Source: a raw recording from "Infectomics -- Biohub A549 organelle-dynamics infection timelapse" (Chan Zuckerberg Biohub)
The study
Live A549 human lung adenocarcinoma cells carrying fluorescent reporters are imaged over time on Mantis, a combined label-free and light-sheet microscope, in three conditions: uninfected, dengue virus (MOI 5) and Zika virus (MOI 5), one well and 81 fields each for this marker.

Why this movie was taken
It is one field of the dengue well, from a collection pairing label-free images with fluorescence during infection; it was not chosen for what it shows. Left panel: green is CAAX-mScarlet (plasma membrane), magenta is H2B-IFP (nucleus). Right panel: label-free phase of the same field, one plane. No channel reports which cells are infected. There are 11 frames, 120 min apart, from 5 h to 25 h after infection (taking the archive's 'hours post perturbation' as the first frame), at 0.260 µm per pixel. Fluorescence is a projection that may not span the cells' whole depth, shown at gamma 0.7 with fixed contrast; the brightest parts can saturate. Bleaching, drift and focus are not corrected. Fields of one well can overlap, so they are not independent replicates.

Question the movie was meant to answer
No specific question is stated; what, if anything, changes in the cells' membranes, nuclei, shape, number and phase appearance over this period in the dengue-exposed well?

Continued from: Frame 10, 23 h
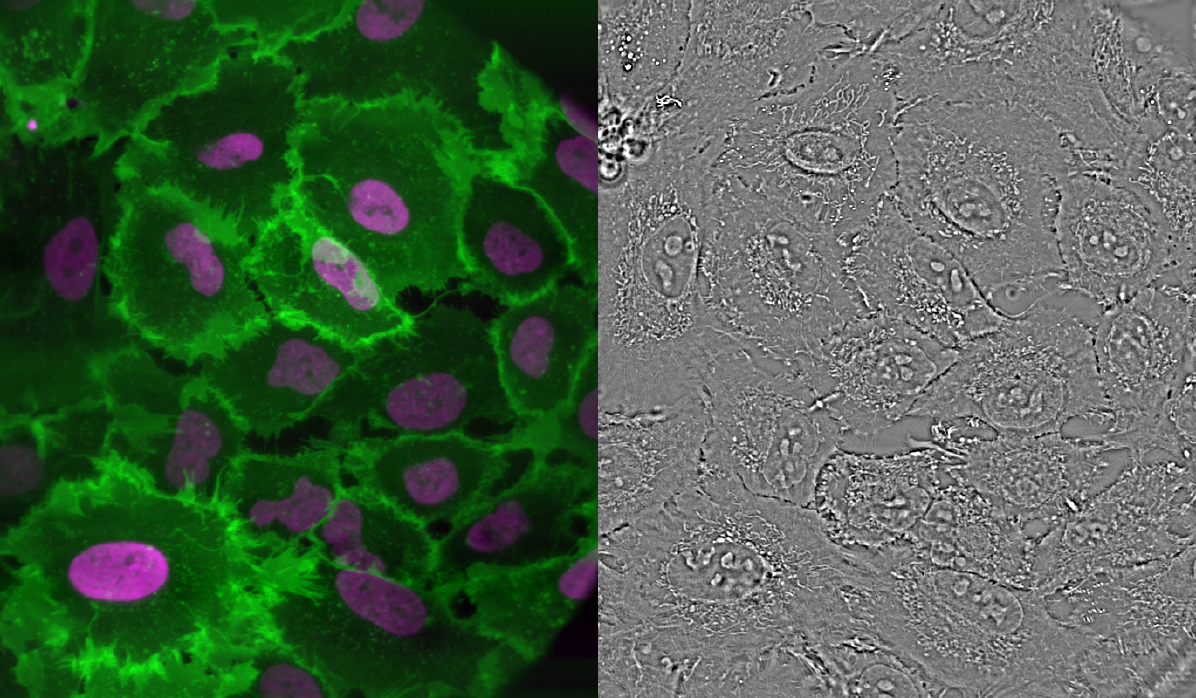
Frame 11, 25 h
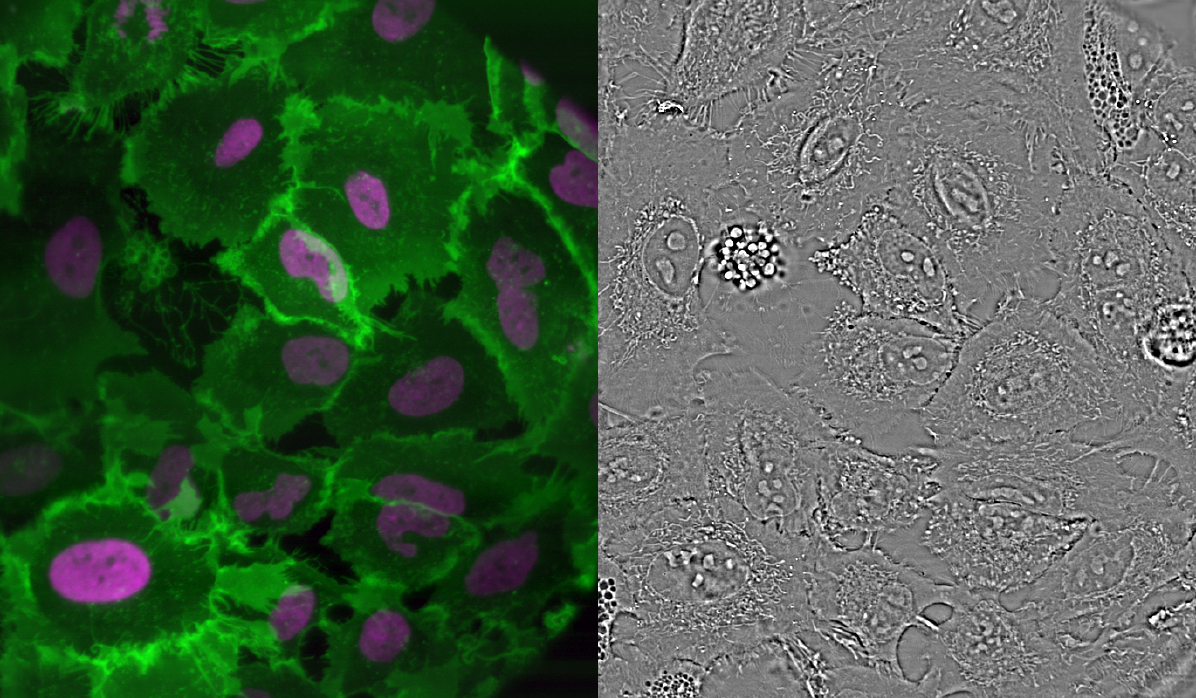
Cell death has opened a hole inside the sheet while division continues around it. The broad cell with the notched nucleus, probably one of the 15 h cell's daughters, has lost its visible nucleus. A cluster of CAAX-lined, rounded bodies, refractile in phase, lies by its former position, beside branching membrane threads on bare substrate. This fits apoptotic blebbing and collapse, with the threads probably retraction fibres left behind. A second refractile, rounded mass with only faint H2B specks has appeared at the far edge; it could be another dying cell or debris from an earlier death. Dengue, mitotic damage and ordinary culture death remain possible causes.

At the upper edge, two separated, parallel H2B masses indicate anaphase, with retraction fibres anchoring the cell. The large oval nucleus below the compact daughters has given way to two smaller ones, probably another division. On the far side, the two nuclei in separate cells at 23 h now touch without a clear CAAX border; cytokinesis may have regressed, or overlap may hide it.

Vacuolation has become striking. The far-margin cell is now packed with round bodies up to about 2 µm across, and similar packs have appeared in cytoplasm at the opposite margin. They are darker in phase than the cytoplasm, whereas dense nucleoli are bright, so they are more likely fluid-filled vacuoles than lipid droplets. Swollen ER or endosomes could produce them. They may reflect stress or infection, but do not identify an infected cell.

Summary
A549 cells spread by pushing out actin-driven lamellae, join at CAAX-rich contacts, and divide by releasing most of their spread area while retraction fibres keep them anchored. From 5 to 13 h, islands separated by bare substrate crawled, reversed direction and met, leaving only small gaps; all clearly visible nuclei stayed in interphase. At 15 h one cell condensed its chromosomes and contracted. By 17 h its two daughters had re-spread into the space. At 21 h another cell reached a metaphase-like plate beside two compact, probable new daughters. Further divisions probably followed by 23 h, and an anaphase was visible at 25 h.

Death and vacuolation appeared late, alongside proliferation. A cell at the upper edge contracted at 21 h and had probably collapsed by 23 h. At 25 h one of the 15 h cell's daughters was probably missing, leaving a hole, membrane threads and nearby rounded bodies, and another refractile mass lay at the far edge. Round vacuole-like bodies began in one marginal cell at 23 h and filled cytoplasm at both margins by 25 h. Dengue may have been replicating throughout, but no label reports it.

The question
The movie answers this partly. Membranes changed from spiky fronts and island edges to broad sheets with extensive contacts (5–13 h), with local openings later. Nuclei shifted, flattened or changed outline, and some divided (15–25 h). Visible nuclei rose from roughly 14 to 22, through both division and migration, although some early cells showed little H2B. Phase showed rounding at mitosis, granular or blebbed remains at 21–25 h, and vacuole-like bodies at 23–25 h. Widespread cytopathic damage was absent.

Three uninfected fields also spread and divided, so these are not dengue effects in themselves. None showed such vacuoles or an unambiguous cell collapse in the 17–25 h frames, although one carried debris and another a briefly contracted granular cell. Another field of the dengue well did show both fresh blebbing and a vacuolated cell, but a third showed neither clearly. With so few fields, one well per condition and no infection reporter, late vacuolation and death are candidates for a dengue effect, not proven ones.

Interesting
1. Round bodies filled cytoplasm at the field margins by 25 h. Their dark phase, opposite to nucleoli, favours fluid-filled vacuoles over lipid droplets. Zika infection can produce ER-derived vacuoles and paraptosis-like death (PMC6971992); whether dengue does so here is a guess. ER, endosome and neutral-lipid labels, with dengue NS3 or dsRNA staining, in mock and infected wells followed past 25 h would test this.

2. Division outcomes may be uneven: compact daughters kept lobed nuclei, two formerly separate nuclei touched at 25 h, and a probable daughter was lost. Organelle indentation, segregation error, failed cytokinesis or simple overlap could explain these; confidence is low, and touching nuclei without a clear border also occur in an uninfected field. Imaging every few minutes in 3D, with lineage tracking and infection and caspase reporters, would distinguish them.

3. The fringed cell never visibly divided, yet its H2B area roughly doubled, from about 150 µm² at 5 h to 290 µm² at 15 h and 330 µm² at 25 h. Most growth accompanied early spreading, which favours flattening, but G2 growth or endoreplication could contribute; saturated early H2B prevents a DNA-content estimate. A FUCCI reporter, DNA-content measurement and 3D nuclear volume would separate these.

